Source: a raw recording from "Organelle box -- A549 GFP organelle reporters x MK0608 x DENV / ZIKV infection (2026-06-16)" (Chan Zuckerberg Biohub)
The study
Live A549 human lung adenocarcinoma cells carrying one GFP organelle marker and one mCherry virus reporter are filmed with or without dengue or Zika virus, and with MK-0608 (an inhibitor of viral genome replication) or its solvent DMSO.

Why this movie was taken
It is one field of well B5, uninfected with 30 µM MK-0608, a drug-only control for the Zika wells; eight fields of this condition were filmed, and fields of one well may overlap. Panels: top left, GFP-TOMM20 (mitochondrial outer membrane), maximum projection that may not span the full cell depth; top right, label-free phase, one plane; bottom left, mCherry pAL17, a ZIKV translocation sensor (from general knowledge, such sensors are ER-anchored and enter the nucleus when cut by viral protease); bottom right, merge, GFP green, mCherry magenta. Spinning-disk confocal, 0.353 µm per pixel. Only 4 frames, 0, 6, 12 and 18 h after the first, so cells can move, divide or detach unseen. Contrast is fixed, gamma 0.7; bright parts can saturate. Bleaching, drift and focus are uncorrected. Nobody chose this field for what it shows.

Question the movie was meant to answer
Without virus but with the drug, what do the mitochondria, the sensor's distribution and the cells look like over 18 h, and does anything change?

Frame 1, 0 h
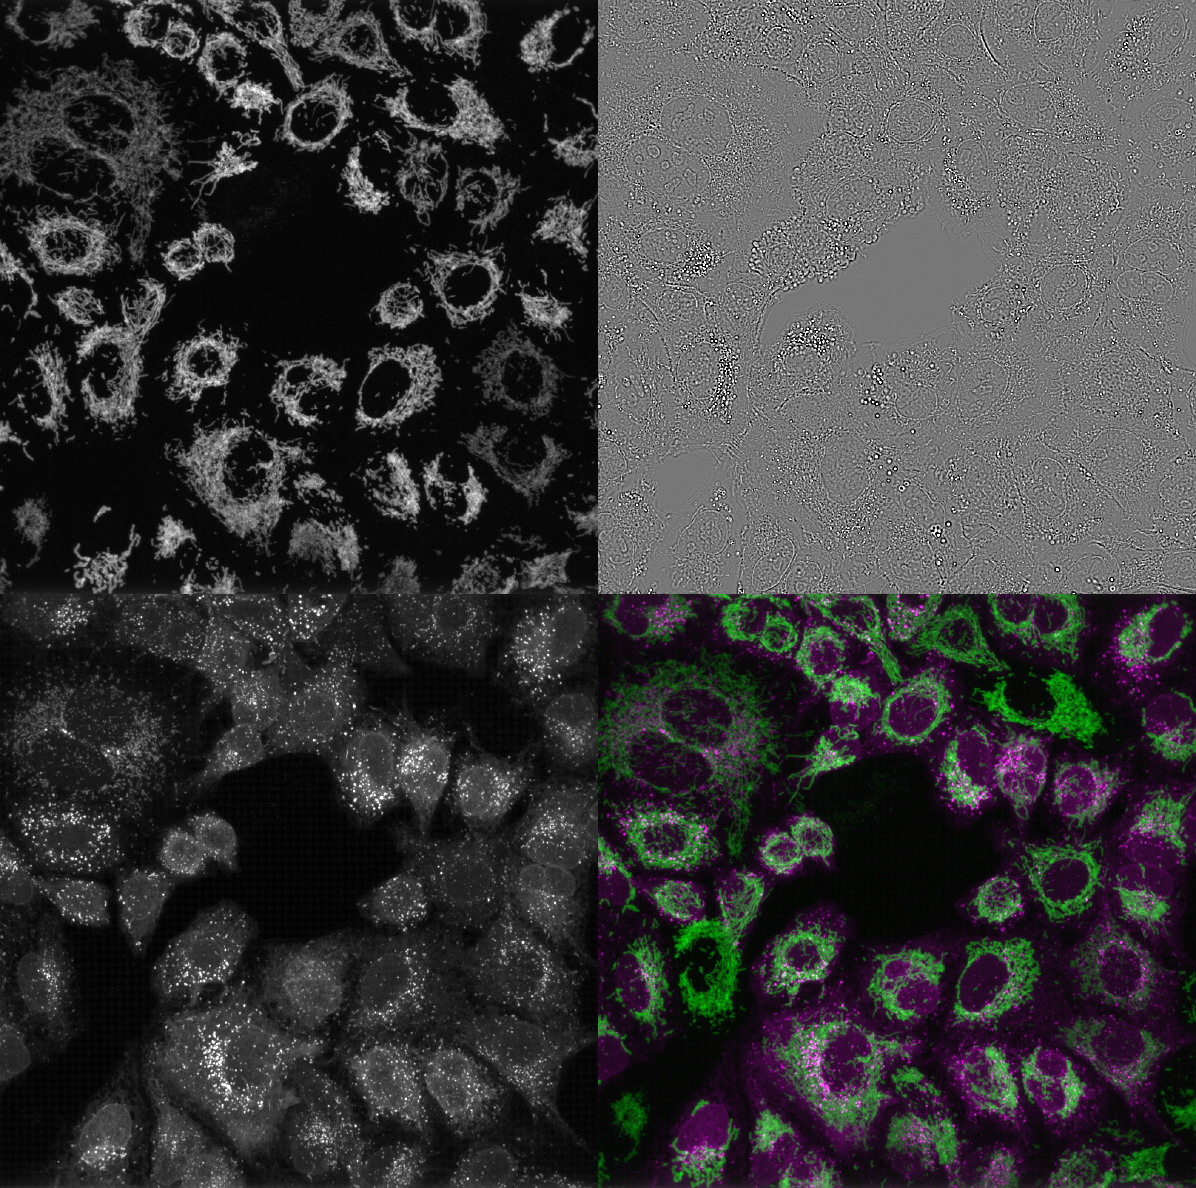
These A549 lung epithelial cells carry two reporters: GFP-TOMM20 outlines the mitochondria, which supply ATP and continually fuse, divide and move along microtubules, while the mCherry sensor should be held at the ER until a Zika protease cuts it and frees it to enter the nucleus. With no virus there is no such protease, so this field sets the sensor's background. It also tests the drug: MK-0608 (7-deaza-2'-C-methyladenosine) is aimed at the viral polymerase [PMC4862633], and related 2'-C-methyl ribonucleotides can stop human mitochondrial RNA polymerase in vitro [PMC3499576], so mitochondrial shape is worth following.

At the start most cells look healthy, spread and attached around a cell-free gap of about 2,000 µm², with a smaller gap nearby. Their mitochondria form mostly tubular networks wrapped around the nuclei, with some shorter pieces at the edges and no widespread fragmentation. One very large cell encloses two nuclei, probably binucleate, and a small adjoining pair could be recent daughters.

The sensor outlines many nuclear rims and makes a lacy mesh in some thin cell margins, as an ER-anchored protein should, and also gathers in bright, often perinuclear puncta, perhaps lysosomes or aggregates. Many nuclei carry signal comparable to the cytoplasm, and a few, such as one in a cell beside the smaller gap, are already evenly brighter than most of it, so some nuclear mCherry is present without infection. Expression varies, and a few cells with strong GFP have almost no sensor. Phase shows refractile granules clustered in some cells, whose cause one frame cannot settle.

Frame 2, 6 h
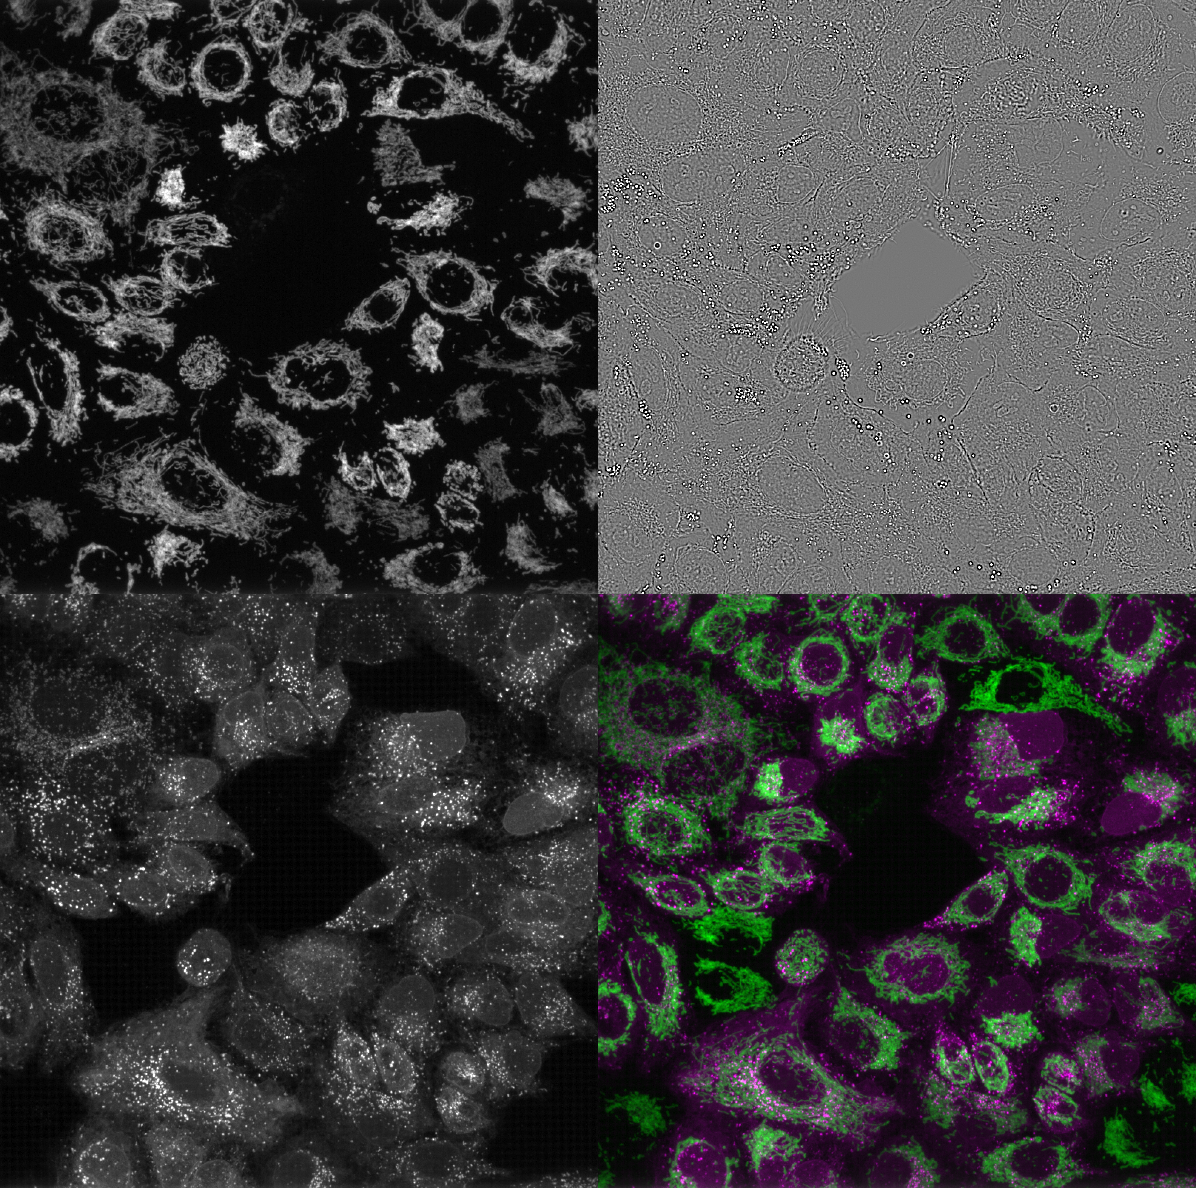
The cells keep dividing and rearranging under the drug, with no sign of general mitochondrial collapse. Two cells with strong sensor signal stood side by side toward the lower right at 0 h; in their places now sit two tight pairs of smaller cells with similarly strong signal. Each cell has most likely divided in the unseen six hours, and their mitochondria are tubular again. One cell below the gap has rounded up on thin retraction fibres, its mitochondria now short pieces scattered through a compact body and its sensor spread with no visible nuclear outline. This is most probably mitosis, when CDK1 with cyclin B activates Drp1 and promotes fission [PMC10378656], although there is no chromatin marker to prove it.

Phase shows that the central gap has shrunk from about 2,000 to 1,250 µm² and the smaller one has closed as cells spread or migrate in; part of the area still dark in fluorescence is therefore occupied by cells with little reporter.

Elsewhere mitochondria remain mostly tubular, and the large binucleate cell persists. The sensor still forms cytoplasmic puncta, and a few nuclei are evenly brighter than most of their cytoplasm, as at 0 h. With no virus present, this is background unrelated to viral protease, perhaps from unanchored or otherwise cleaved sensor. Refractile granules are less clumped and more widely scattered; their identity remains unclear.

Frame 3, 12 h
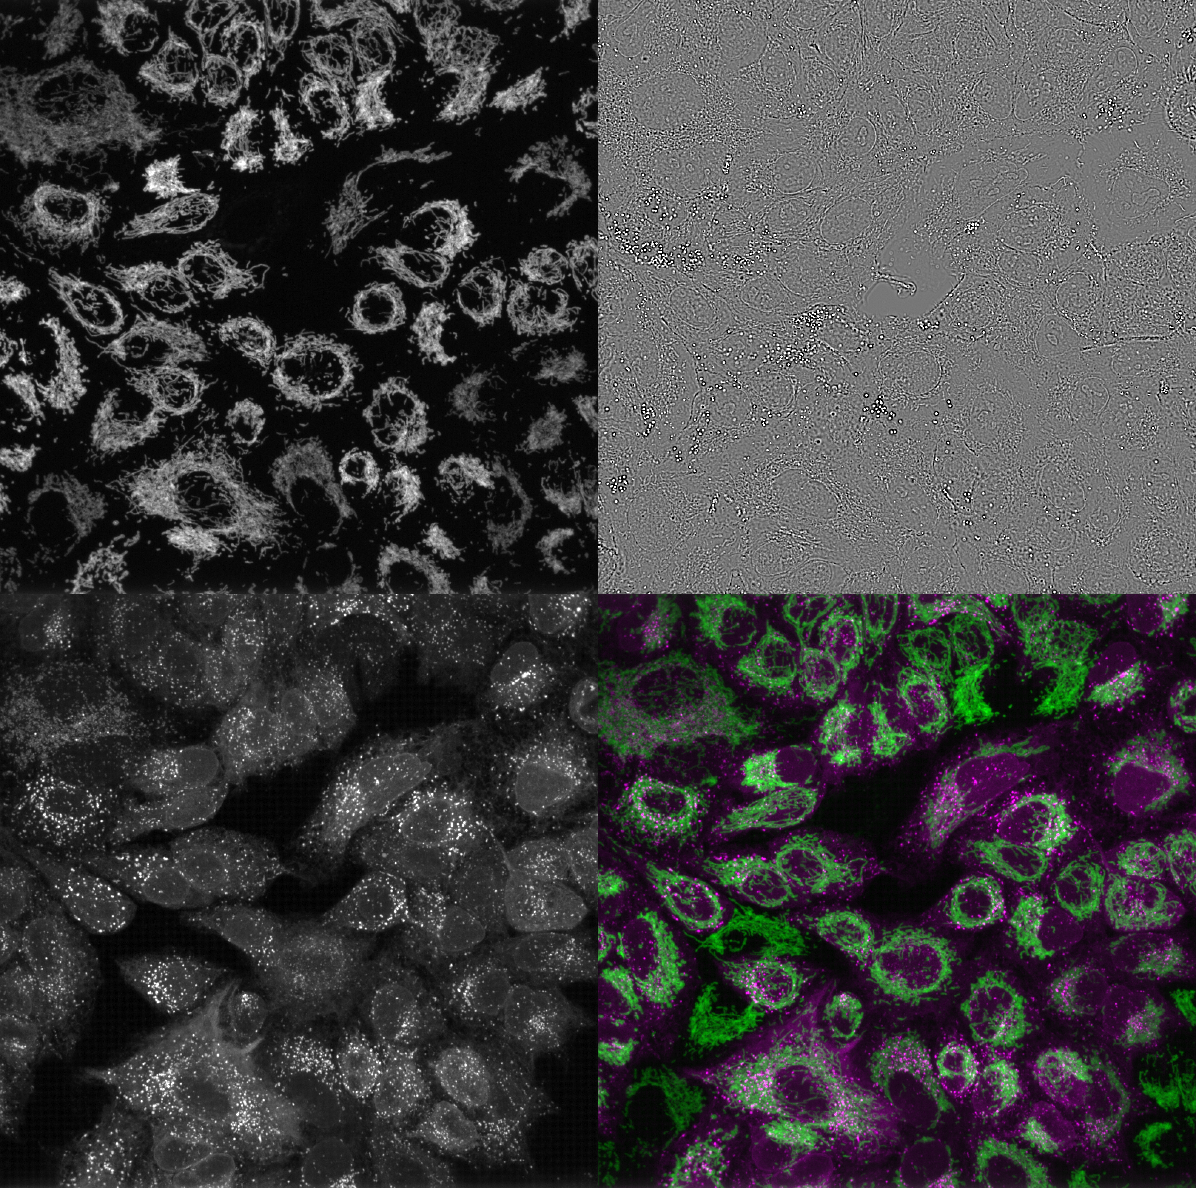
The sheet is still closing its gap: phase shows only about 320 µm² of the central opening left. Neighbouring cells have spread or migrated inward, including an elongated cell above the gap whose mitochondria are drawn out along its length. The cell that had rounded below the gap is gone as a sphere, and spread or compact cells with tubular mitochondria occupy the area. That fits completed mitosis and re-fused mitochondria, but with six hours unseen I cannot assign daughters. One compact pair at lower right has moved apart, as daughters would. A new round cell at the right edge is probably in mitosis: sensor and mitochondria fill its rim but are excluded from a dark central zone, where condensed chromosomes would lie, although part of the cell is out of view.

TOMM20 networks remain largely tubular, so 12 h of drug brings no general fragmentation, though this does not measure respiration. The large cell still shows two nuclei in phase and as two ovals in the sensor. They lie farther apart than at the start, and its mitochondria have gathered mainly around the upper nucleus and between the two, leaving the lower one thinly covered. The sensor keeps its puncta and a few nuclei brighter than most of their cytoplasm, so the virus-independent background persists. Refractile granules have regrouped into clumps.

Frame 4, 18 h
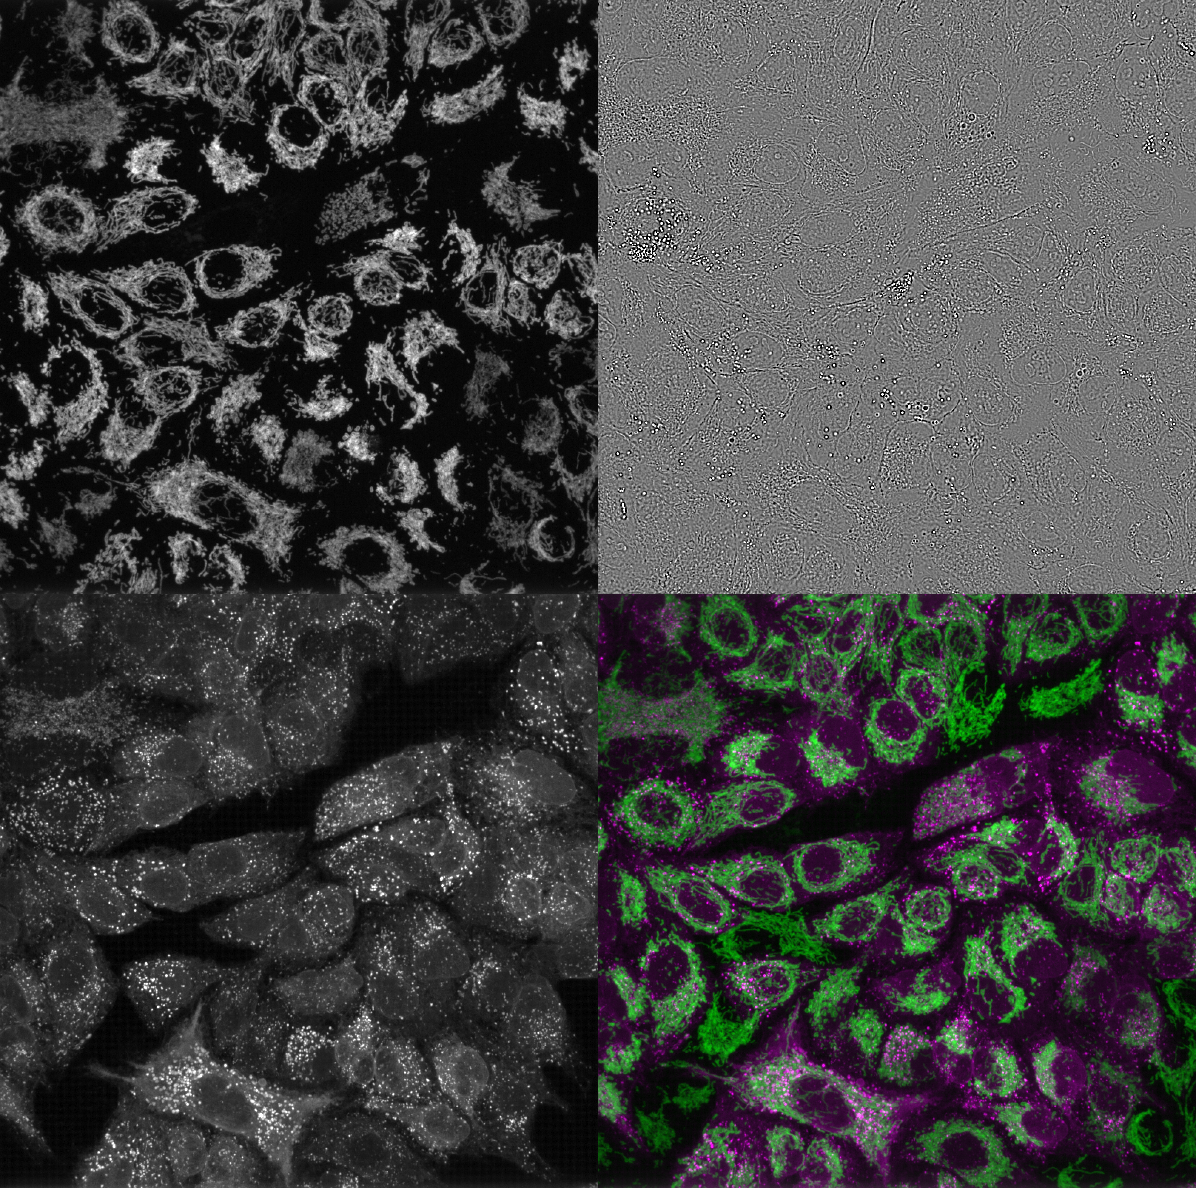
The sheet has closed: phase now shows cells across the former central opening. Dark strips remain in the sensor signal, and some hold cells with strong TOMM20 but little sensor, so those mark low expression rather than bare surface.

Most cells keep tubular networks, and across the field the share of short mitochondrial pieces has barely changed since 12 h. A few cells differ. What is probably the elongated cell above the gap has shortened and broadened, and its drawn-out filaments are now mostly short pieces. A few cells in the lower centre also hold short, rounded or ring-like mitochondria. Fission, local stress, crowding or preparation for division could explain this. Cells with short, rounded mitochondria also occur in an uninfected DMSO field of the same experiment at this time, so they do not point to MK-0608.

The round cell at the right edge is no longer round, consistent with completed mitosis, though daughters cannot be assigned. The very large cell still shows two nuclei in phase, now about 30 µm apart with its mitochondria massed in the band between them. This supports a binucleate cell, though a tightly joined pair is not excluded. Sensor puncta persist, as do a few nuclei brighter than most of their cytoplasm, with no general shift of sensor into nuclei, confirming a steady virus-independent background through 18 h.

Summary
A549 cells keep a continuous sheet by spreading, migrating and dividing, while mitochondrial fusion and fission reshape their networks. At 0 h the cells surround an open gap of about 2,000 µm², with mostly tubular TOMM20 networks around their nuclei. By 6 h the gap is down to 1,250 µm², two strongly sensor-positive cells have been replaced in place by two tight pairs, most likely their daughters, and one cell below the gap has rounded up with short, scattered mitochondria, most probably in mitosis. By 12 h only about 320 µm² of the gap is left, spread or compact cells occupy the rounded cell's place, and another round cell, probably mitotic, appears at the right edge. By 18 h the sheet covers the former gap, and TOMM20-positive area has grown from about 35 to 45% of the field, fitting continued proliferation, although migration also contributes and no division was caught in progress. Most networks stay tubular, but an elongated cell above the gap, probably the same one seen at 12 h, now holds mostly short mitochondria, as do a few cells in the lower centre. One very large cell shows two nuclei in all four frames; they move from about 19 to 30 µm apart while its mitochondria gather between them. Throughout, the sensor marks nuclear rims and cytoplasmic puncta over a weaker pool that includes nuclei.

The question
The movie answers this partly. All four frames show that most cells stay attached and keep tubular mitochondria under 30 µM MK-0608 without virus, while phase shows the gap closing. The share of short mitochondrial pieces across the field does not rise in 18 h, whereas the same measure rises in a Zika field with DMSO. The sensor is present in many nuclei from 0 h, and a few are evenly brighter than most of their cytoplasm in every frame, without a general increase. In that Zika field most nuclei become evenly filled and far brighter than their cytoplasm by 18 h. Weak nuclear mCherry in a single cell therefore does not indicate infection, but a field-wide nuclear shift differs from this background. The main changes are crowding, cell rearrangement and mitochondrial shortening in a few cells at 18 h. An uninfected DMSO field of the same experiment also closes its gaps and contains cells with short, rounded mitochondria, so nothing here points to the drug, but one field of each cannot exclude a small effect, and TOMM20 shape cannot report respiration or mitochondrial transcription. Six-hour gaps hide divisions and deaths.

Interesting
1. The cell above the gap that has short mitochondria at 18 h has strong sensor signal and dim TOMM20. Probably the same cell already had a bright nucleus at 6 and 12 h, but at 18 h its nucleus no longer stands out. A neighbour to its right, also dim in TOMM20, keeps a nucleus about twice as bright as the surrounding cytoplasm from 6 to 18 h without fragmenting, so a bright nucleus alone does not predict shortening. Stress, high reporter load or approaching mitosis remain possible. Confidence is low, from one cell tracked across six-hour gaps. Frequent imaging with chromatin and membrane-potential dyes, and scoring fragmentation against sensor level in DMSO and drug, would test it.

2. Some cells have strong TOMM20 but little sensor, and phase shows cells where both reporters are nearly dark. Silencing or a mixed population is likely. I am confident of the variation, not of its cause. Sorting, regrowing and measuring transgene copies and transcripts would separate these; it matters because such cells could be infected without reporting it.

3. Refractile granules are clustered at 0 h, more scattered at 6 h and partly reclustered by 12–18 h. They could be lipid droplets, vacuoles or surface debris. Confidence in the redistribution is moderate, since phase is one plane; in identity, low. Lipid and lysosome dyes with z-stacks, with and without drug, would identify them.

